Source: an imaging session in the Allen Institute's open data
# Visual cortex with nothing to look at: local bursts in a running mouse, and different cells when it stops

A mouse runs at 60 cm/s in front of a blank screen. Its speed is nearly steady and there is no picture, yet its primary visual cortex (V1) is far from uniform. Every few seconds, somewhere in a block of cortex 0.4 mm across, a patch of neurons becomes active together. In the clearest cases some forty cells at its core, three times the usual number, fire for about a second through the depth of the block. The next burst usually comes somewhere else.

When the mouse stops, the cortex changes in another way. Its busiest cells lose nearly half their activity, and some normally quiet cells, scattered across the whole block, begin to fire. An average over all the cells shows little of this.

These observations come from 3,225 neurons in one mouse over 187 seconds. The session lasted 75 minutes, but the available cell signals end almost two minutes before the first visual stimulus. This is therefore an account of ongoing activity, and it says nothing about responses to the task.

## The circuit and the experiment

Layers 2 and 3 of V1 combine visual input from layer 4 and the thalamus with feedback from other cortical areas and signals about movement and arousal. Most of their neurons are excitatory pyramidal cells. Above them lies layer 1, a mat of axons and dendrites with a few inhibitory neurons. Neighbouring cells look at neighbouring parts of the visual field. Their preferences for features such as orientation are largely intermixed, with only weak clustering (Ringach and colleagues, 2016, Nature Communications).

The mouse was a five-month-old female whose neurons, excitatory and inhibitory alike, were engineered to make the calcium indicator jGCaMP8s. The indicator was tethered to ribosomes, which concentrates it in cell bodies and reduces the glow of surrounding fibres. A two-photon microscope imaged eight stacked planes, each 400 µm square, 10.7 times a second. Here a cell counts as active during a calcium transient, a brightening that stands well clear of noise and of the surrounding tissue. Weak firing will often be missed.

The planes lay at nominal depths of 36 to 276 µm, beginning among the sparse cells of layer 1. Cells were most densely packed at 202 and 230 µm, then a third fewer and a third larger in cross-section at 276 µm. That sequence resembles layer 4 giving way to layer 5, so the stack may reach deeper than its nominal depths suggest.

The mouse was at an early stage of learning to lick for water when a flashed grating changed orientation. In the task's first quarter of an hour it answered 45 of 46 changes, though it cut short 72% of trials by licking early. In the last half hour it answered only 14 of 170. The minutes described here are the wait before that task. The animal ran faster than 40 cm/s for 92% of the time and covered about 107 metres. It made one long pause and two momentary stops.

## 1. Neurons fire in brief bursts that are local in width and extend through depth

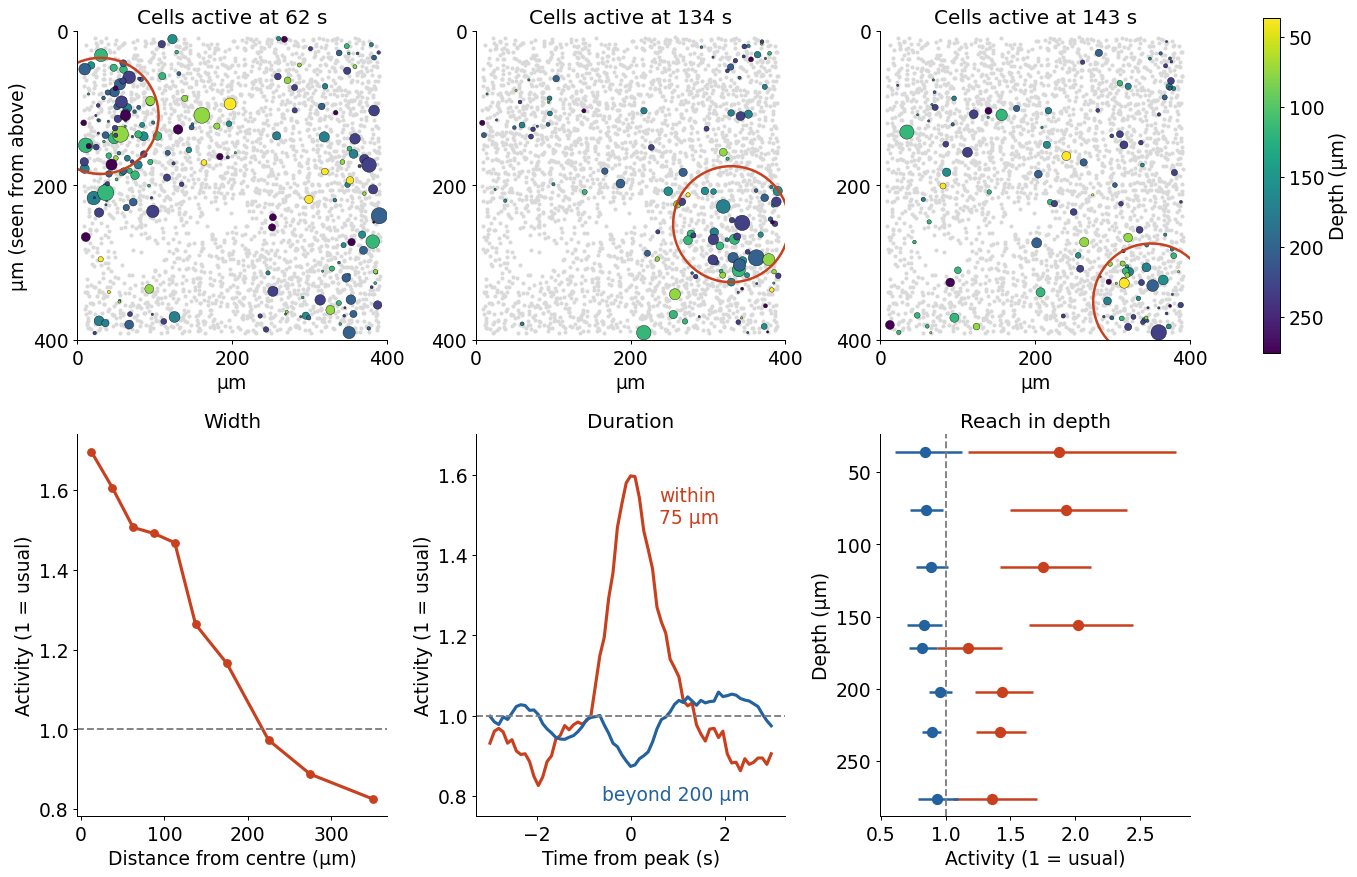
*Top: three clear bursts, with all depths overlaid. Coloured dots are active cells, larger for stronger activity; rings have a radius of 75 µm. Bottom: the average burst, measured in planes that played no part in locating it. Bars are 95% intervals.*

The block produced 44 local bursts, or 14 a minute. A burst here is a moment when cells within 75 µm of some point were far more active than their own habits and the rest of the field would predict. Shuffling positions, even among equally bright and busy cells, left fewer than two bursts on average. The count depends on where the line is drawn: a looser criterion gives 72 and a stricter one 15. Bursts are probably the large end of a continuum.

A typical burst recruited about 40 of the roughly 300 cells in its core. That is 12% of them, against a usual 4%, so most neighbours stayed out. The participants came from a median of seven of the eight planes. Bursts occurred all over the field, and were about as common in the first half of the recording as in the second (20 and 24).

Picking out peaks exaggerates them, so the fairest measure comes from cells that were not used to find the burst. When six planes showed one, cells at the same spot in the other two were 1.6 times as active as usual. This excess fell to half about 125 µm from the centre and was gone by about 200 µm. It lasted 0.9 seconds at half height, including the decay of the indicator. Activity nearly doubled in the upper four planes and rose 1.2- to 1.4-fold in the lower four, least at 172 µm. The two sets were probably imaged by separate laser beams, so that step may be partly optical.

A local change in blood flow or background light is an unlikely cause. The tissue between cells brightened by only 4%, too little to mimic transients of about 40%. Nor did bursts follow the measured behaviour: speed, acceleration and licking were unremarkable at those moments.

The whole field changed little during a burst, with 6.0% of cells active against a usual 5.5%. Cells more than 200 µm away were 11% less active than usual. That could be surround inhibition, but a burst is also easier to notice against a quiet background, so the dip is weak evidence.

What starts a burst is unknown. In other work, stimulating small groups of V1 neurons mainly suppressed cells more than 30 µm away (Oldenburg and colleagues, 2024, Nature Neuroscience). Excitation spreading sideways from a few cells therefore seems an unlikely explanation for a patch 250 µm wide. My guess is a shared input aimed at one part of the visual map, from the thalamus or a higher area. It need not be internally generated. No record of the eyes or face was available, and a moving whisker or an eye movement could supply a local visual signal even with a blank screen.

## 2. Cells have recurring partners, but each burst draws a different mixture

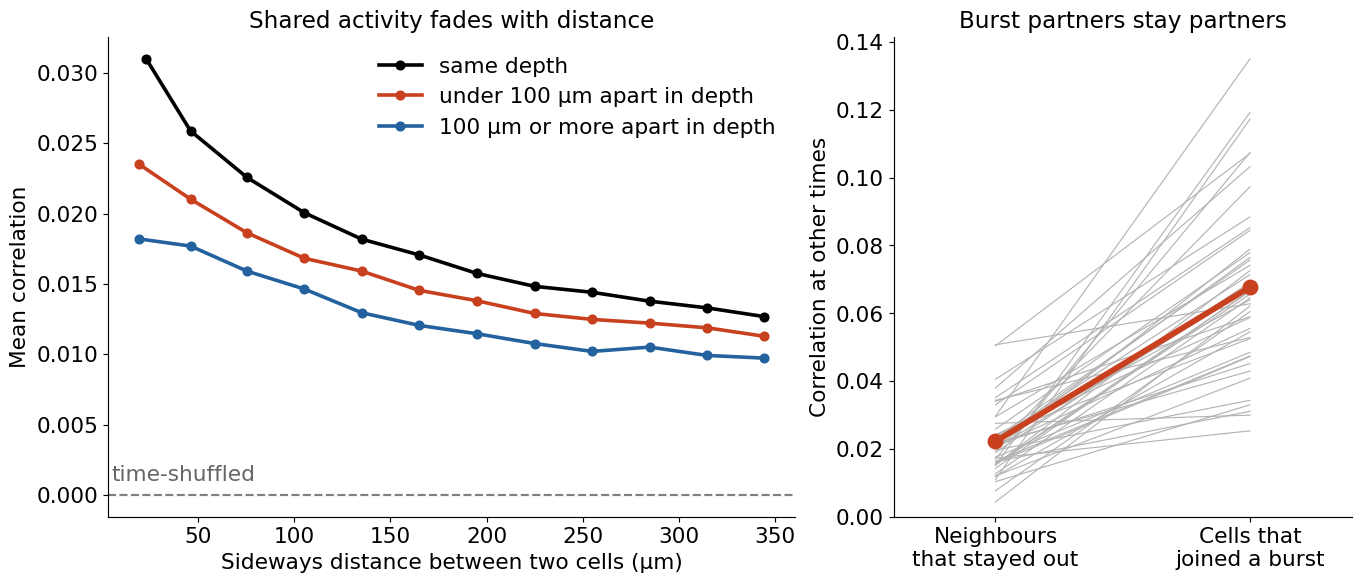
*Left: correlation between pairs of cells during running. Right: each grey line is one burst, and the red line is the mean.*

Two neurons picked at random were almost independent, with a mean correlation of 0.014. Most of that was shared across the whole field, where the fraction of active cells swung between about 3.5% and 9% regardless of running speed. The rest depended on position. Cells in different planes correlated at 0.022 when nearly above one another and at 0.011 when more than 300 µm apart sideways. The local excess halved over about 110 µm, close to the scale of the bursts. It persisted between cells 100 µm or more apart in depth, which cannot be one cell seen twice.

Position was only part of the story. Cells that joined the same burst correlated at 0.068 during the rest of the recording, more than five seconds away from that burst. Equally active neighbours that had stayed out correlated at 0.022. The difference had the same sign for all 44 bursts. Neighbours that happened to be active together at an arbitrary moment also stayed correlated, at 0.052. Bursts thus expose partnerships that operate much of the time.

Those partnerships were loose. Two bursts at nearly the same place shared only 31% of their cells, where 23% would be expected simply because some cells fire often. A patch may hold several overlapping groups, although unreliable or undetected firing in one larger group could look the same.

Groups of coactive cells are known in layers 2 and 3 of V1, and some keep their core members for weeks (Pérez-Ortega and colleagues, 2021, eLife). A plausible mechanism here is that a local input reaches the whole patch, and cells with common inputs or mutual connections cross threshold together. Whether the partners prefer the same visual features could not be tested.

One oddity remains unexplained. Shared activity was stretched along one direction of the cortical surface: cells 100 to 250 µm apart correlated at 0.016 along it and 0.012 across it. The bias appeared in every quarter of the recording and in large transients alone. It could reflect a stretched visual map. However, the direction coincides with the microscope's scan lines, so an instrumental cause remains possible.

## 3. Stopping shifts activity towards different cells

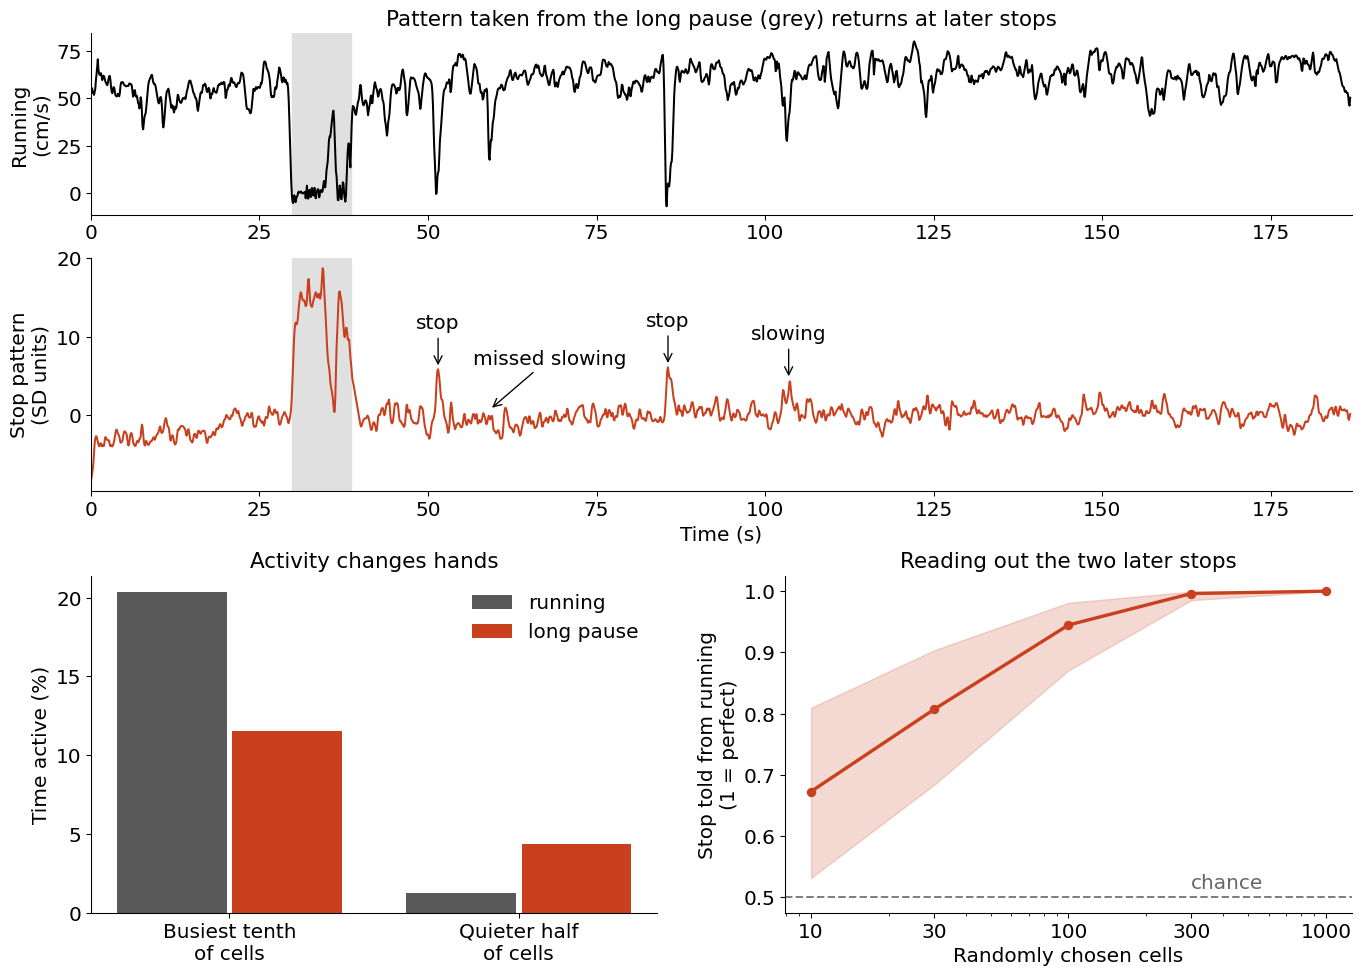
*Top: running speed, and how strongly the population resembles its state in the long pause, in standard deviations (SD). The match inside the grey band is high by definition; the later peaks are the test. Bottom right: median and middle half of random sets of cells.*

Thirty seconds in, the mouse broke off running for about nine seconds, with one short restart, and licked 23 times without reward. In this pause 248 neurons, 7.7% of the population, rose more than one standard deviation above their mean. Equally long stretches elsewhere typically raised 1.1% of cells that far, and never more than 4.0%. These pause cells were active for 33% of the pause that defined them, 13% of the two later stops and only 3% of the running time.

Other cells gave way. The busiest tenth of the population, ranked on a later stretch of the recording, dropped from being active 20% of the time to 12%. The quieter half rose from 1.3% to 4.4%, so the gap narrowed without reversing. Both changes lay well outside the range seen during nearby running. A cell that looks nearly silent in a running mouse may therefore be one that fires in another state.

The net change was small, and even its sign depended on the measure. Somewhat more cells were active in the pause (7.1% against 5.2%), while average fluorescence was slightly lower. Unlike the members of a burst, pause cells were spread over the whole field with only slight clustering. They were commonest at 172 µm (14% of cells) and rarest at 76 µm (3%).

In front of a grey screen, as this one presumably was, running is known to raise the average activity of excitatory cells and of all three main inhibitory classes (Pakan and colleagues, 2016, eLife). The busy cells that slowed could thus be of either kind. If some are interneurons, their slowing might release quiet pyramidal cells. This is a guess, since cell types were not identified. Stillness, licking and probably a change of arousal also coincided in this one pause.

## 4. The population reports a stop just after it begins, and says little about speed

The pattern of the long pause came back. Over the remaining 145 seconds its two strongest appearances, each about six standard deviations high, fell exactly on the two momentary stops. One of those stops involved no licking, so licking is not required. The third strongest came at a slowing to 27 cm/s. The match was imperfect, though: a sharper dip to 17 cm/s did not evoke the pattern at all.

The pattern followed the action. At the start of the long pause and at the two later stops, it reached half height 0.2 to 0.5 seconds after speed had halved. The indicator adds some delay, but nothing here suggests that these cells announce the decision to stop. They more probably receive news of it, through movement-related input or changed sensation.

The news was widely distributed. On a scale where 0.5 is chance and 1 is perfect, ten random cells separated the later stops from running with a score of about 0.7. Thirty cells reached 0.8, a hundred 0.95 and three hundred more than 0.99. The average of all cells scored 0.42, no better than chance. These figures rest on just two stops, totalling 1.3 seconds.

The brain can shift when an animal brakes, and that may contribute, because even nearly silent cells and the tissue between cells carried the stop signal. It is unlikely to be the whole explanation. Large transients alone identified the stops almost perfectly and with the same timing.

Speed within a run was another matter. While the mouse varied its pace by about 7 cm/s around a mean of 62, all the cells together predicted only 3 to 6% of the variation in stretches they had not been fitted to. Nearly silent cells tracked it too, so some of that may be tissue movement. The drive from locomotion may be saturated at these speeds, but the changes were a ninth the size of a stop, and three minutes is little time in which to find a weak code.

## 5. An opening surge is commonest in layer 1 and fades within seconds

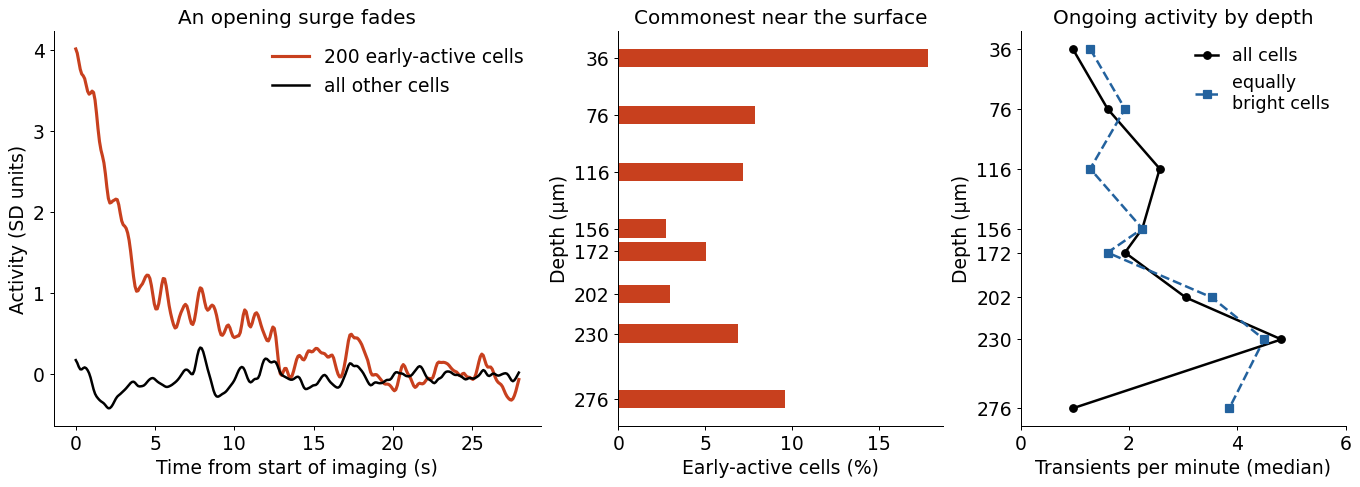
*Left and middle: cells that were strongly active in the first three seconds. Right: transient rates over the whole recording, for all cells and for cells within one band of brightness.*

When imaging began, 11% of cells were already active, twice the later level. Two hundred neurons (6.2%) stood more than two standard deviations above their usual level for the first three seconds. Later windows of that length typically held 0.4% such cells, and at most 2.7%. The surge decayed with a time constant of about four seconds. A fifth of it remained at five to ten seconds, and it was essentially gone by twenty.

The most superficial cells were the most likely to take part. At 36 µm, 18 of 101 cells did so, against 5.8% of all deeper cells. The deepest plane came second, at 10%. The mouse ran at a similar pace during and after the surge. General bleaching does not fit either, because the early cells were 42% brighter than they were later, while the median cell differed by 2% at most.

This looks like adaptation to an alerting event. The scanner makes a sound as it starts, and the display changed state in the preceding four seconds. Auditory cortex is known to signal loud sound onsets to V1, where a small set of layer 1 interneurons gates their effect (Deneux and colleagues, 2019, eLife). Such a route would suit the superficial bias. But the surge happened once, and sound, light and a brief effect of the laser on some cells cannot be separated.

## 6. A minority of cells does most of the detected firing, and a deep band is busiest

At a typical moment about one cell in twenty was active, yet 88% produced at least one transient within the three minutes. The median cell produced 2.2 a minute. The busiest tenth supplied 34% of all transients, the busiest fifth 54% and the quieter half only 11%. Cells kept their places in this order, with a rank correlation of 0.84 between the two halves of the recording.

Some of that inequality is visibility. The brightest fifth of cells showed 6.7 transients a minute and the dimmest fifth 0.6. Firing itself makes a cell brighter, so the two causes cannot be fully separated.

A step in depth remained among equally bright cells. Those at 202 and 230 µm produced a median of just over 4 transients a minute, against 1.6 at 172 µm and above. The dim, deepest plane is ambiguous: it looked nearly as busy when cells were matched for brightness, but quiet (1.3) when they were matched for signal relative to noise. Visual responsiveness is known to rise from layer 2 towards layer 4 (O'Herron and colleagues, 2020, eNeuro). The busy band here is the densely packed one, and may be layer 4 itself, receiving ongoing drive from the thalamus.

## What this adds up to

In this mouse, two kinds of organisation stood out against the field-wide swings. One was local and brief: loose groups of partners, about a quarter of a millimetre wide, firing through the imaged depth. The other was widespread and tied to behaviour, changing which cells were active when the animal stopped. The first rests on dozens of events and is the firmer result, while the second rests on three.

If the bursts continue during the task, some flashed gratings would arrive on a cortex in which one patch is already more active than its neighbours. Averaging over nearby cells would not remove that variation, because they share it. Whether it affects what the mouse sees is a question for the rest of the hour.

